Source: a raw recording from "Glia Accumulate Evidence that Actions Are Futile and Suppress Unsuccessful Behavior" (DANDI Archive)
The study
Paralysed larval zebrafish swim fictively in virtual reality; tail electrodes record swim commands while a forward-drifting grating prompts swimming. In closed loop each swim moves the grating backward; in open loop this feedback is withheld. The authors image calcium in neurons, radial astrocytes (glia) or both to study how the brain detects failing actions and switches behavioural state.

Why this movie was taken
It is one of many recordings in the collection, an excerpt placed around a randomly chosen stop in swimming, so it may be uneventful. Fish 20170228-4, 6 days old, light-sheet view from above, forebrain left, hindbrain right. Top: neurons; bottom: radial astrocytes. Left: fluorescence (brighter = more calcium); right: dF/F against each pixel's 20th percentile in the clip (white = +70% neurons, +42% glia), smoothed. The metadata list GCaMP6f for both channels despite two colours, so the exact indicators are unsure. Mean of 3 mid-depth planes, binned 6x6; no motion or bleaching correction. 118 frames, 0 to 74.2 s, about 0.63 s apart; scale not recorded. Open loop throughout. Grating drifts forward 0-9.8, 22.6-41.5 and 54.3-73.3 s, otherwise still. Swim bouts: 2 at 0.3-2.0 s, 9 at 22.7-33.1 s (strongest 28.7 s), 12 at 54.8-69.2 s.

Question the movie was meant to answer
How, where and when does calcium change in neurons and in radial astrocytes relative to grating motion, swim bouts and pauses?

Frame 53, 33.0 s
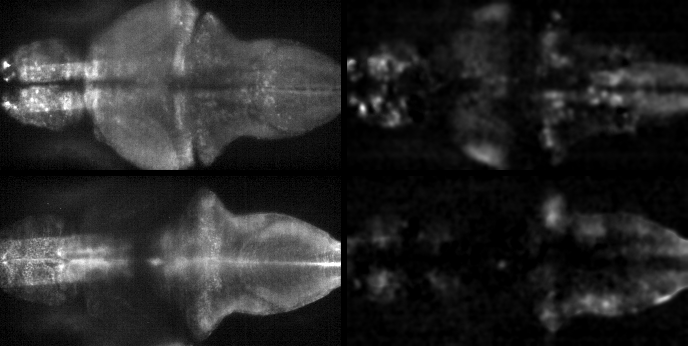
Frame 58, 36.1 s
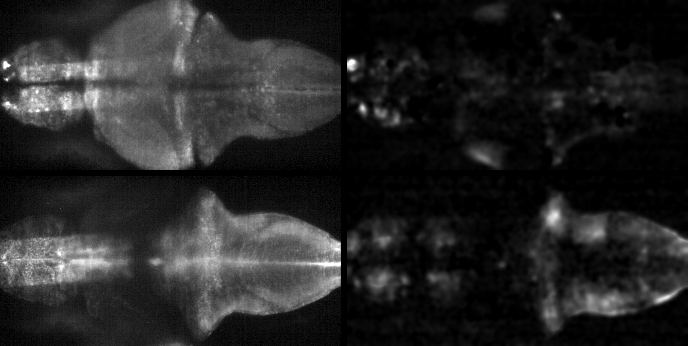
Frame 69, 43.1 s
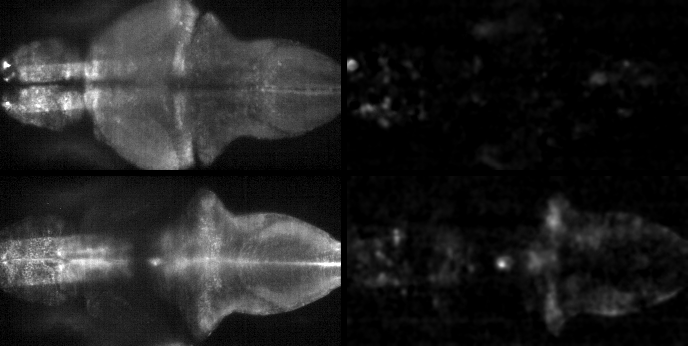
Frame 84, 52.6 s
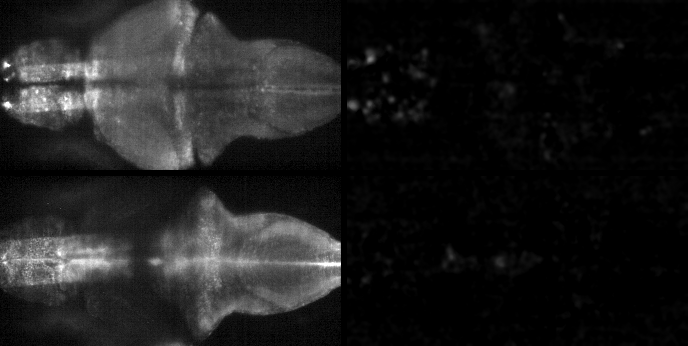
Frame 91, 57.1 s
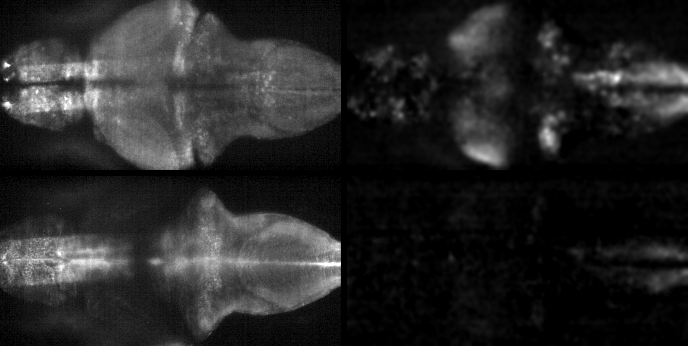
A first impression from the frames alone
Flank glia respond in sharp-edged territories, and a different territory dominates each round. Seen: this flank does not fill smoothly. In round 1 a column and wedge brighten (3.2-14.0 s). In round 2 a block just behind the corner brightens and ends at a straight border across the flank (33.0-38.1 s). In round 3 a compact spot near that border dominates and grows (62.2-74.2 s), with a dark notch between it and the caudal flank at 63.4 s. Known: radial astrocyte processes divide up neuropil, and the hindbrain is segmented. Inference: failed swimming may be recorded by a changing set of single-cell or segmental domains, each with its own threshold or refractory state, so the averaged glial signal hides which cells did the accumulating.

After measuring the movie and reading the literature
Different glial patches lead in successive swim rounds
In one fish larva, three rounds of ineffective swimming each lit a different patch of support cells (glia) most brightly along one side of the hindbrain, although the whole strip responded every time and local nerve-cell activity repeated closely.

First, what limits the claim. It rests on three rounds in one fish; at best-matching phase, 0 of 2 other informative fish show it. Planes and single cells could not be separated, noradrenaline was not imaged, and the source paper could not be opened.

Within those limits the observation is real. Radial astrocytes raise calcium when swimming fails. Along the upper hindbrain flank a lateral column leads round 1 (23% dF/F), a more rostral block leads round 2 (20%, while the column reaches 7%), and a compact spot leads round 3 (44%). All 45 flank tiles respond in all 3 rounds, and the leading tile differs in each, so these are gain peaks on a common response, not switches.

The round-2 block ends in an edge about 3 px wide. At that place the step reverses in round 1 and vanishes late in round 3, so a vessel, shadow or segment border does not explain it. Image shift is at most 0.1 px.

Three controls carry the argument. Other glial regions repeat: the corner region at 0.68-0.78 and the caudal end at 0.53-0.77 between rounds, against 0.00, -0.08 and 0.26 for the upper flank and 0.22-0.44 for the lower. Matching any phase with any phase does not rescue the upper flank (0.07-0.44). And the neuronal map of the same flank repeats at 0.80-0.98.

Several results cut against the reader's story, or mine. Maps also change within rounds, with window-to-window r as low as 0.18 in round 3, so 'a territory per round' is too static. Refractoriness predicts negative fine correlation between successive rounds, which is not seen; only a coarse tile rank for rounds 1 and 2 is slightly negative (-0.28). The apparent growth of the spot is mostly complete by 66 s once the flank-wide rise is removed, and its later medial shift may be a second patch.

I favour a shared drive with variable local gain in small groups of astrocytes. Coincident spontaneous events are less likely: 0 began at rest in 15 s against 20 in 38 s of response, though rest was short and another fish does show them. Uneven noradrenaline release remains open.

The nearest opened paper reports individual mouse cortical astrocytes responding variably to three rounds of glutamate while the mean rise is similar. What is left is a behavioural, radial-astrocyte case beside a repeating neuronal map. Averaging three planes could create or blur the border but not the change between rounds; the excerpt could have caught an unusual trio. Unaveraged planes over this fish's full recording would decide it.

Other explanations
1. Spontaneous local glial transients coinciding with the response (about 12%). Tested: compact flank events beginning at rest 0 in 15 s, against 20 in 38 s of response (7 upper, 13 lower; threshold 0.06). An even rate would give none at rest with P about 0.001, but events are not independent and the rest frames also set the baseline. For it: 378 has such events at rest (2 upper and 1 lower in 21.5 s), 365 has one, and isolated spots are visible in 377. Events gated by the drive remain possible.
2. Different input to different places each round (about 13%). For: swim trains differ in number and timing. Against: the neuronal map repeats at 0.76-0.98. Sparse noradrenergic axons were not resolved, so different noradrenaline release is not excluded.
3. Phase: rounds compared at different stages of one travelling sequence (about 5%). For: maps evolve within a round. Against: best-phase r stays at 0.07-0.44 on the upper flank.
4. Shift, shadow, vessel, bleed-through, scaling (about 3%). Against: shifts at most 0.1 px; the border reverses sign; absolute dF is also dissimilar (0.31-0.54 upper); neuron-glia spatial r -0.24 to 0.15.
5. Fixed rhombomere borders alone (about 2%). A fixed bias may remain: the x245-262 zone is hottest on both flanks late in round 3.
6. Plane averaging can overlap cells at different depths and so make or blur a border. It cannot by itself change a map from round to round without motion in depth; axial motion was not measured, though the repeating neuronal map argues against it.

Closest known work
Nearest opened: PMC11062919 (passages; Nature 2024). The response profile of an individual cortical astrocyte to three sequential rounds of glutamate release at the same location was variable, while the average rise was similar. Same: changing participation over three rounds under a similar mean. Differs: mouse slice, local uncaging, rounds at least 25 min apart. Left as new here: the same kind of variability in radial astrocytes during behaviour, beside a repeating neuronal map, in one fish.
PMC12265949 (passages): noradrenaline drives astroglial calcium in futility-induced passivity. Same behaviour and cells; a search for heterogeneity terms found no such passage.
PMC12889612 (passages): astrocyte calcium after futile swims, shown as brainwide averages; no match for 'heterogene', 'domain' or 'trial-to-trial'.
PMC8706707 (passages): zebrafish cerebellar radial glia, changing numbers of synchronised cells and gap-junction-dependent waves; spontaneous, no repeated behavioural rounds.
PMC12284069 (passages): habenular astrocytes; nothing relevant returned.
PMC10783638 (radial astrocyte synchronization, Neuron 2023): not in the open collection, known only by citation; may be relevant.

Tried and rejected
Drift, saturation, static shadow or vessel edge, bleed-through and display scaling rejected. Phase mismatch and choice of quiet baseline rejected as full explanations. Changing neuronal map rejected. Refractory alternation not supported. Fixed segmental border rejected. 'One flank only' rejected: the lower flank also repeats poorly and holds the brightest ROI of round 3 (0.58 against 0.44). Occurrence in other fish not supported: 378's weak mean-map repeat was largely phase. My own 13-fold growth of the spot is withdrawn as threshold-inflated; about 4-fold after background correction. The neuronal part of a check failed and was redone in a check. A guessed PMC id opened an unrelated paper and was ignored.

